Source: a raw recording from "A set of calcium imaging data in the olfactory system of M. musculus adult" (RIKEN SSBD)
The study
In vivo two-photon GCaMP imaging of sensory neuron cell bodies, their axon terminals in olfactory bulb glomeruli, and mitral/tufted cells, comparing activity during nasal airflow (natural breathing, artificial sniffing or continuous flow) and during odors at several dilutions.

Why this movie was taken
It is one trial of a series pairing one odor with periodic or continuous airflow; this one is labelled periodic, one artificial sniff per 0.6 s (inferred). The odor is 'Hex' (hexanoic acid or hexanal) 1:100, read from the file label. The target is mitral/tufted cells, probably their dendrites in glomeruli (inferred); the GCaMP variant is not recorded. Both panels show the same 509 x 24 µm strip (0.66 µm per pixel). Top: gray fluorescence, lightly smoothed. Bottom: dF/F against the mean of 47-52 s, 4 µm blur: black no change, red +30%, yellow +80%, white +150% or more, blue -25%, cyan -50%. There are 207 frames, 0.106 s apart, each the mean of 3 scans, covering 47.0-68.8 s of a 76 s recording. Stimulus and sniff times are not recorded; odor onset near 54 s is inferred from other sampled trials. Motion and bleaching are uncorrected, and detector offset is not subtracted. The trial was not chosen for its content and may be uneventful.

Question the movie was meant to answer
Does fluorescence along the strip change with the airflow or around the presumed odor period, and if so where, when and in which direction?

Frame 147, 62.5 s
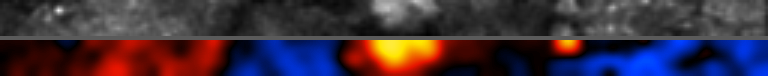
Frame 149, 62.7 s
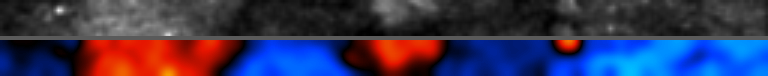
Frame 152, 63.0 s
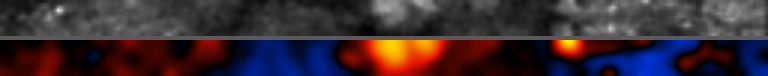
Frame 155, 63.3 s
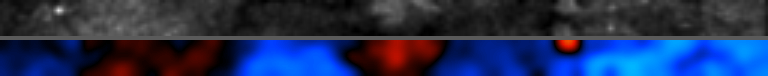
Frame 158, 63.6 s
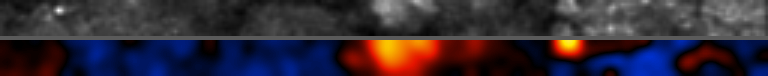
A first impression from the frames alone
Patch that barely followed airflow before odor bursts with sniffs after odor. Seen: the mid-strip core swings weakly before odor, falls to about 25% by 61.3 s, then returns to about 80-95% at 61.9 and 62.5 s and to 65-70% at 63.0 and 63.6 s, dropping deeply between and dwindling over several seconds. Recorded in the notes but not shown here: these bursts occur in another pulsed-airflow trial but not in steady airflow. The low before the bursts argues against slow indicator decay. Inference: each sniff lifts residual odor to highly sensitive receptors, or odor temporarily increases mechanosensitivity. The second would be a short-lived trace of odor written into the airflow response.

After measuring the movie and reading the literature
A weakly sniff-following glomerulus pulses after odor ends
In two of two pulsed-airflow trials from one mouse, a patch of olfactory bulb that had barely followed the airflow pulsed with nearly every artificial sniff for seconds after an odor ended, and in two of two steady-airflow trials it did not; leftover odor is the simplest cause but was not tested.

Untested first: nothing here measures odor in the nose, varies dilution, images receptor neurons, or switches flow after odor, so the cause cannot be told. Everything comes from one strip, one patch and one odor, two trials per condition.

Seen. The strip crosses several glomerulus-like regions of presumed mitral/tufted dendrites. Under pulsed air most swing with the 0.6 s sniff; the rounded mid-strip patch hardly does. After odor it drops to near baseline at 61.5 s and then bursts with each sniff. In the main movie 12 of 12 later cycles, and in Hex_31 11 of 11, exceed the largest pre-odor swing. Peaks fade over about 3 s, not strictly monotonically. In 2 of 2 steady-flow trials the patch only decays, tau 0.32 s, and stays below its pre-odor level. The bursts fill the patch outline and lateral motion there is small. Neighbouring airflow-following regions swing less after odor, so stronger air pulses are unlikely. Averaging three scans, smoothing and colour scaling cannot make this rhythm; the colour panel does compress its size. The observation stands; the minimum is at 61.5 rather than 61.3 s.

Inferred. The reader offered residual odor or temporary mechanosensitization. I lean to residual odor (about 65%). In 2 of 2 pulsed trials the left glomerulus also keeps sniff-locked signals two to three seconds after odor, in 0 of 2 steady-flow trials. Burst timing is 69-103 ms behind a neighbouring region, against 32-39 ms before odor and about 0 during it: compatible with a dilute stimulus, not with a mere gain increase of the earlier airflow response.

Against that reading: in both pulsed trials the first clean sniff is nearly silent in the patch while far-left and left traces show a peak (by eye). Burst lag does not grow steadily as bursts fade. A small spot to the right stays elevated to the movie's end. Post-odor suppression is widespread, which suits a bulb-circuit after-effect. The flow contrast is also confounded: under steady flow the odor response is modulated at 0.6 s, so odor was probably pulsed there, and residue may differ for that reason too. Moreover both residue and sensitization would need pulses, so the contrast does not separate them.

Literature. The record has no text, and the source paper was not found. The nearest paper opened, PMC8059884, shows glomerular glutamate outlasting odor; PMC3610170 shows sniff-dependent signals at offset. Patterson 2013 ('odor afterimage') could not be opened. What remains possibly new is a single glomerulus switching from weak to strong sniff following after odor under pulsed flow only.

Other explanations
1) Temporary rise in airflow sensitivity of this receptor channel, about 15%. For: needs pulses; first sniff silent; spot stays elevated. Against: burst phase moved later by about 35-70 ms from the pre-odor patch, also seen against the phase-stable far-left area (from about -6 degrees to +27 to +40 degrees), so not a simple gain increase; but the weak pre-odor patch signal (R2 0.54-0.67) may include neighbouring light. No direct test. 2) Bulb-circuit after-effect gated by ordinary sniff input, about 18%. For: mid and right areas fall below baseline after odor, the left glomerulus loses its airflow response (26 to 4-10), the patch itself falls below baseline under steady flow, and the first sniff is silent. Against: the increase is confined mainly to the patch and the spot. No direct test. 3) Imaging artefact, about 2%: slow indicator decay, motion, focus, bleaching, display. Against: steady-flow tau 0.32 s, repeat in Hex_31, patch mean lateral shift about 0.3 px or less (SD about 0.2). A small focus change is not excluded; texture of the right area changes after odor. 4) Larger air pulses after odor: disfavoured, since other airflow-following areas weaken.

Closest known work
Nearest opened: PMC8059884 (passages): glutamate onto mitral/tufted tufts, including prolonged increases that return slowly to baseline after odor offset. Same: glomerular activity outlasting odor. Differs: no pulsed-versus-steady flow contrast in passages read. Also PMC3610170 (passages): mitral/tufted glomerular imaging in awake mice, apparent responses at odor offset if sniff bursts occur; there sniff rate changed, here it is fixed. Nearest by title but unread: PMC3761593 (Patterson, Lagier, Carleton 2013, '...persist as an odor afterimage'), attempted and not in the open collection; it may already contain the post-odor part. Matsumoto 2009 (persistent mitral discharge), seen only as a reference. Others opened (passages): PMC3578271 OFF responses of juxtaglomerular cells; PMC3027679 flow and sorption shape bulb responses; PMC6385289 odorant metabolites released from mucus by airflow; PMC9352350 very sensitive hexanal glomerulus and measures against odor carry-over; PMC8092659 prolonged receptor depolarization blocking new spikes in NCKX4 knockouts; PMC6397952 concentration-change coding; PMC4672005 nothing relevant in passages; PMC6882960 activity after odor in another area. PMC10957668, PMC10157098, PMC4585128: opened, no match for the words searched. Left as possibly new: one glomerulus switching from weak to strong sniff following after odor, under pulsed but not steady flow.

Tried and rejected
Indicator decay: rejected (tau 0.32 s under steady flow, first trough +8%). Lateral motion: unlikely (mean about 0.3 px or less at the patch; up to 0.7 px elsewhere in one steady-flow trial). Light spread: unlikely as cause of bursts, not excluded for the weak pre-odor signal. Stronger air pulses: disfavoured. Simple gain increase: disfavoured by phase. Averaging: each frame is the mean of 3 scans (0.106 s), which blurs but cannot create a 0.6 s rhythm seen only after odor in one condition; 6 frames per sniff limit single-peak timing, so lags come from multi-cycle fits. Smoothing and the 47-52 s reference cannot do so either, since gray traces show the bursts. Excerpt: movie ends at 68.8 s of 76 s, before full recovery; anything before 47 s is unseen. Gray clipping affects at most about 1% of pixels per frame, and burst means are well below it. A check crashed on Hex_31; redone in a check. A formal per-ROI test of the first clean sniff was not run.

